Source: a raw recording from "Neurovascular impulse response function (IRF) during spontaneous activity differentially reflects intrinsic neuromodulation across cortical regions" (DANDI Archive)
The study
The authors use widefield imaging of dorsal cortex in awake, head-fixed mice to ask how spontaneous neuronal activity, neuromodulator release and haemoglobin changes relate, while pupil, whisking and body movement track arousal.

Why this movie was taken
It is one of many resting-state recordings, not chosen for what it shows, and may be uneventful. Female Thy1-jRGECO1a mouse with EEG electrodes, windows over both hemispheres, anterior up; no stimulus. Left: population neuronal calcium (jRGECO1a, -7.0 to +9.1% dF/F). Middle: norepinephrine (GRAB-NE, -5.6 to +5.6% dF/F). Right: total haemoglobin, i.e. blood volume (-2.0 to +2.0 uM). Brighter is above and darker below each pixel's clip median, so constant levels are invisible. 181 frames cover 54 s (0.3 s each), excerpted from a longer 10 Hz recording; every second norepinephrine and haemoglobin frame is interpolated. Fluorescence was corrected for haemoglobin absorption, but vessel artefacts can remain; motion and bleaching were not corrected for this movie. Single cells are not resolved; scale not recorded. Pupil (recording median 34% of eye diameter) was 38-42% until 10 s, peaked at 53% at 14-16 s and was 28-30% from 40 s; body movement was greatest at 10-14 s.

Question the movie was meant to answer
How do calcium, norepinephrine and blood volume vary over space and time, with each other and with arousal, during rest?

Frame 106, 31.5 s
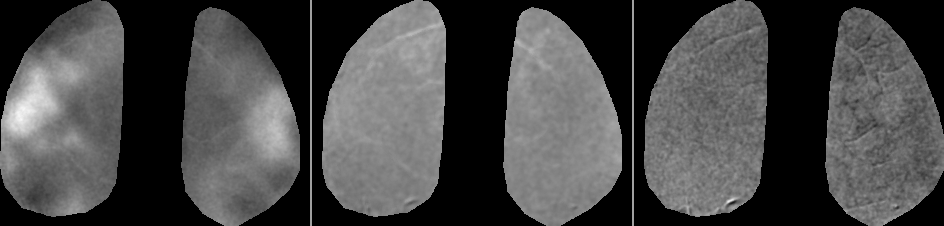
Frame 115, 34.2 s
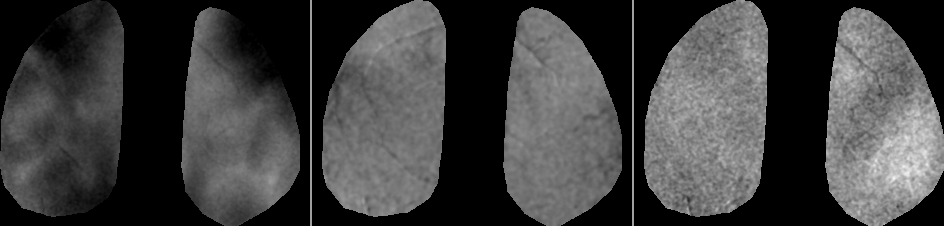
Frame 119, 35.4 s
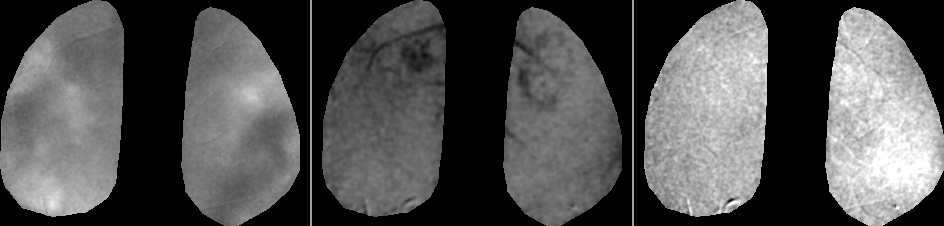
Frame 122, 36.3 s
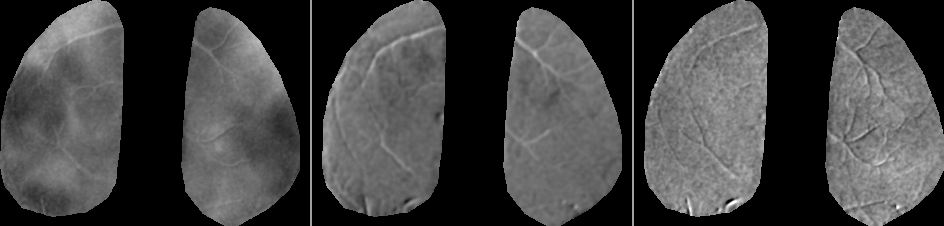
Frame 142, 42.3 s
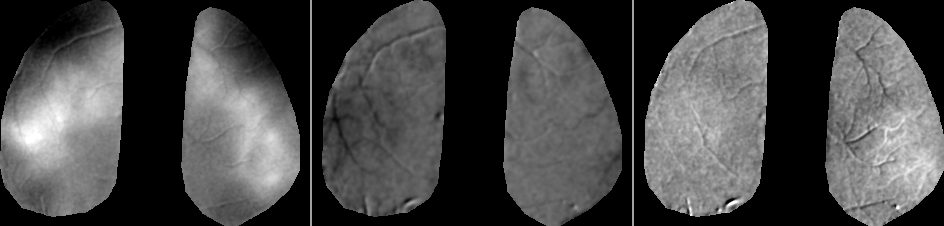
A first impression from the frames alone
The norepinephrine patch and rings do not always change together, so one fixed gain map may not explain them. Seen: at 29.1 s only the lower right ring is clearly dark, while the upper ring and left patch are near their surroundings. At 35.4 s, and again at 44.7-46.2 s, the left patch and right rings are dark. At 49.2-50.7 s the lower right ring and left patch dominate, and at 51.3 s the upper right ring is strongly dark again. At 13.5-13.8 s the right rings already stand out while the rest of the cortex is only modestly raised. Established: uneven viral expression changes local sensor brightness and background fraction, which gives roughly fixed relative amplification. Inference: the notes favour fixed sensor expression, but changing ratios between fixed sites suggest something further, such as local release or uptake, different sensor kinetics at high expression, or local blood and motion effects added to the gain map.

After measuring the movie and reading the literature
Norepinephrine-sensor rings are not fixed gain marks
Ring-shaped spots that exaggerate a norepinephrine sensor's signal do change partly independently of each other, mostly in step with blood volume at the same instant, and similar rings of unknown cause appear in three mice and differ between recordings of the same animal.

Three anterior sites in this mouse, two rings on the right and a patch on the left, exaggerate the norepinephrine (NE) signal. The reader saw that they do not always change together. That is confirmed: at 28.8 s the lower ring is 1.4% darker than its surround and the upper ring 0.2%; at 44.4 s both are about 1% darker.

A fixed gain still describes most of it (r = 0.98-0.99). For the two right rings, adding local blood volume raises cross-validated R2 from 0.74 to 0.93, beyond any time-shifted control. Over four movies of three mice this holds in 8 of 11 rings, always best at zero lag. When the lower ring is selectively dark, blood volume is higher around it than around the upper ring in 25 of 30 samples. The likely cause is imperfect haemoglobin correction, but that is inferred. Evidence against a simple version: blood volume also explains about half of the residual at ring-free places, the mutant sensor does not show the expected negative tissue slope, NE and blood volume are anticorrelated, and the left patch is not explained in either run. Local NE release is not needed for the right rings and remains open for the patch.

Checking other movies changed the picture. Gain maps show rings in all three GRAB-NE mice, none in the mutant-sensor mouse, and none in a second recording of one ringed mouse. My first filing missed the rings in rec_16137773. In the present mouse two of three sites differ in size between runs. Within this clip all three rims lie about 2 px further in during the second half; vessels moved at most 1 px. High-NE frames have the larger rim in 8 of 9 rings, so the shift may follow NE level, or blood volume, rather than time; after differencing only one of the three shifts clearly survives. A moving boundary would look like a ring in a map of change from the median.

So the reader was right that one fixed gain map is not enough. For the right rings the main extra term follows blood volume, which was among the reader's options. What the rings are remains unknown: sensor loss, tissue reaction and new vessels are untested. The deciding data are raw fluorescence, recording dates, HbO and HbR, motion traces and histology.

Nearest published result opened: PMC12119086, uneven haemodynamic contamination of GRAB signals. The ring sites and their change between recordings were not found in the searches made, and the source paper could not be read.

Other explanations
1. Strictly fixed gain: rejected for the right rings (0.74 vs 0.93) and because rim position changes with NE level. About 5%.
2. A boundary that moves with NE or blood volume: a disc that swells at high NE gives an outer rim when bright and an inner rim when dark. Outer radius is larger in high-NE frames in 8 of 9 rings over 4 movies (16 of 18 ring-halves); not tested against a null for this split, and NE and HbT levels are confounded. Could act together with the best explanation. About 20% as main cause.
3. Real local NE release or uptake: remains open for the left patch; for the right rings little is left after HbT. A true vascular response to NE should lag rather than peak at zero. About 8%.
4. Sensor saturation or slow kinetics: squared and lagged NE terms add almost nothing, although a level-dependent rim is a nonlinearity they do not cover. About 5%.
5. Motion: motion proxies alone give CV R2 0.27, 0.02, 0.27 and add nothing after HbT and vessel. Vessels moved 0-1 px between halves, and one common shift cannot contract three rings. Contributor only.
6. Calcium crosstalk: no calcium ring and calcium adds nothing.
7. New vessels, bone or meninges, or sensor loss at the centre, as cause of the rings: HbT has at most weak ring contrast (1.21/1.17, 1.08/0.97, 1.20/1.14). Untested.

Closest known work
PMC12119086 (opened, passages) is the nearest: haemodynamic occlusion differs over cortical area and depth, and widefield GRAB-NE1m responses resemble GFP responses. Same: blood absorption resembles NE signal. Left as new: ring-shaped high-gain sites, unequal changes between sites after haemoglobin correction, and their difference between recordings.
PMC11177117 (opened, passages): similar imaging system and correction; no rings in the passages read.
PMC11134306 (opened, passages): local and global GRAB-NE2h fields decouple at about 15 um by two-photon; resembles the local-release reading at far smaller scale.
PMC7266618 (not opened; abstract): sinus AAV9 gives wide expression. PMC11265795 (not opened; abstract): confined aberrant calcium waves after AAV; no calcium ring here.

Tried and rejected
Squared and lagged NE, trend, posterior HbT (0.824, 0.726, 0.784), motion proxies, calcium: no better than local HbT. Main-movie masks on the other run failed for the left patch (CV -0.05), so masks were redrawn there: lower 0.585 to 0.929 (null 0.624), upper 0.751 to 0.886 (0.776), left 0.638 to 0.631 (0.644). Ring masks are chosen from the gain map, which favours high gain; displaced masks were not chosen that way. rec_16137773 was first judged ring-free from eight frames; its gain map corrected that.
Processing: panels are haemoglobin-corrected, smoothed 0.8-1.5 px, at 0.6 s, shown as change from the clip median. Correction could create the HbT dependence, and median subtraction makes a moving edge look like a ring. Rings cover tens of pixels, so smoothing or interpolation did not create them. A 54 s excerpt cannot separate drift from NE level.

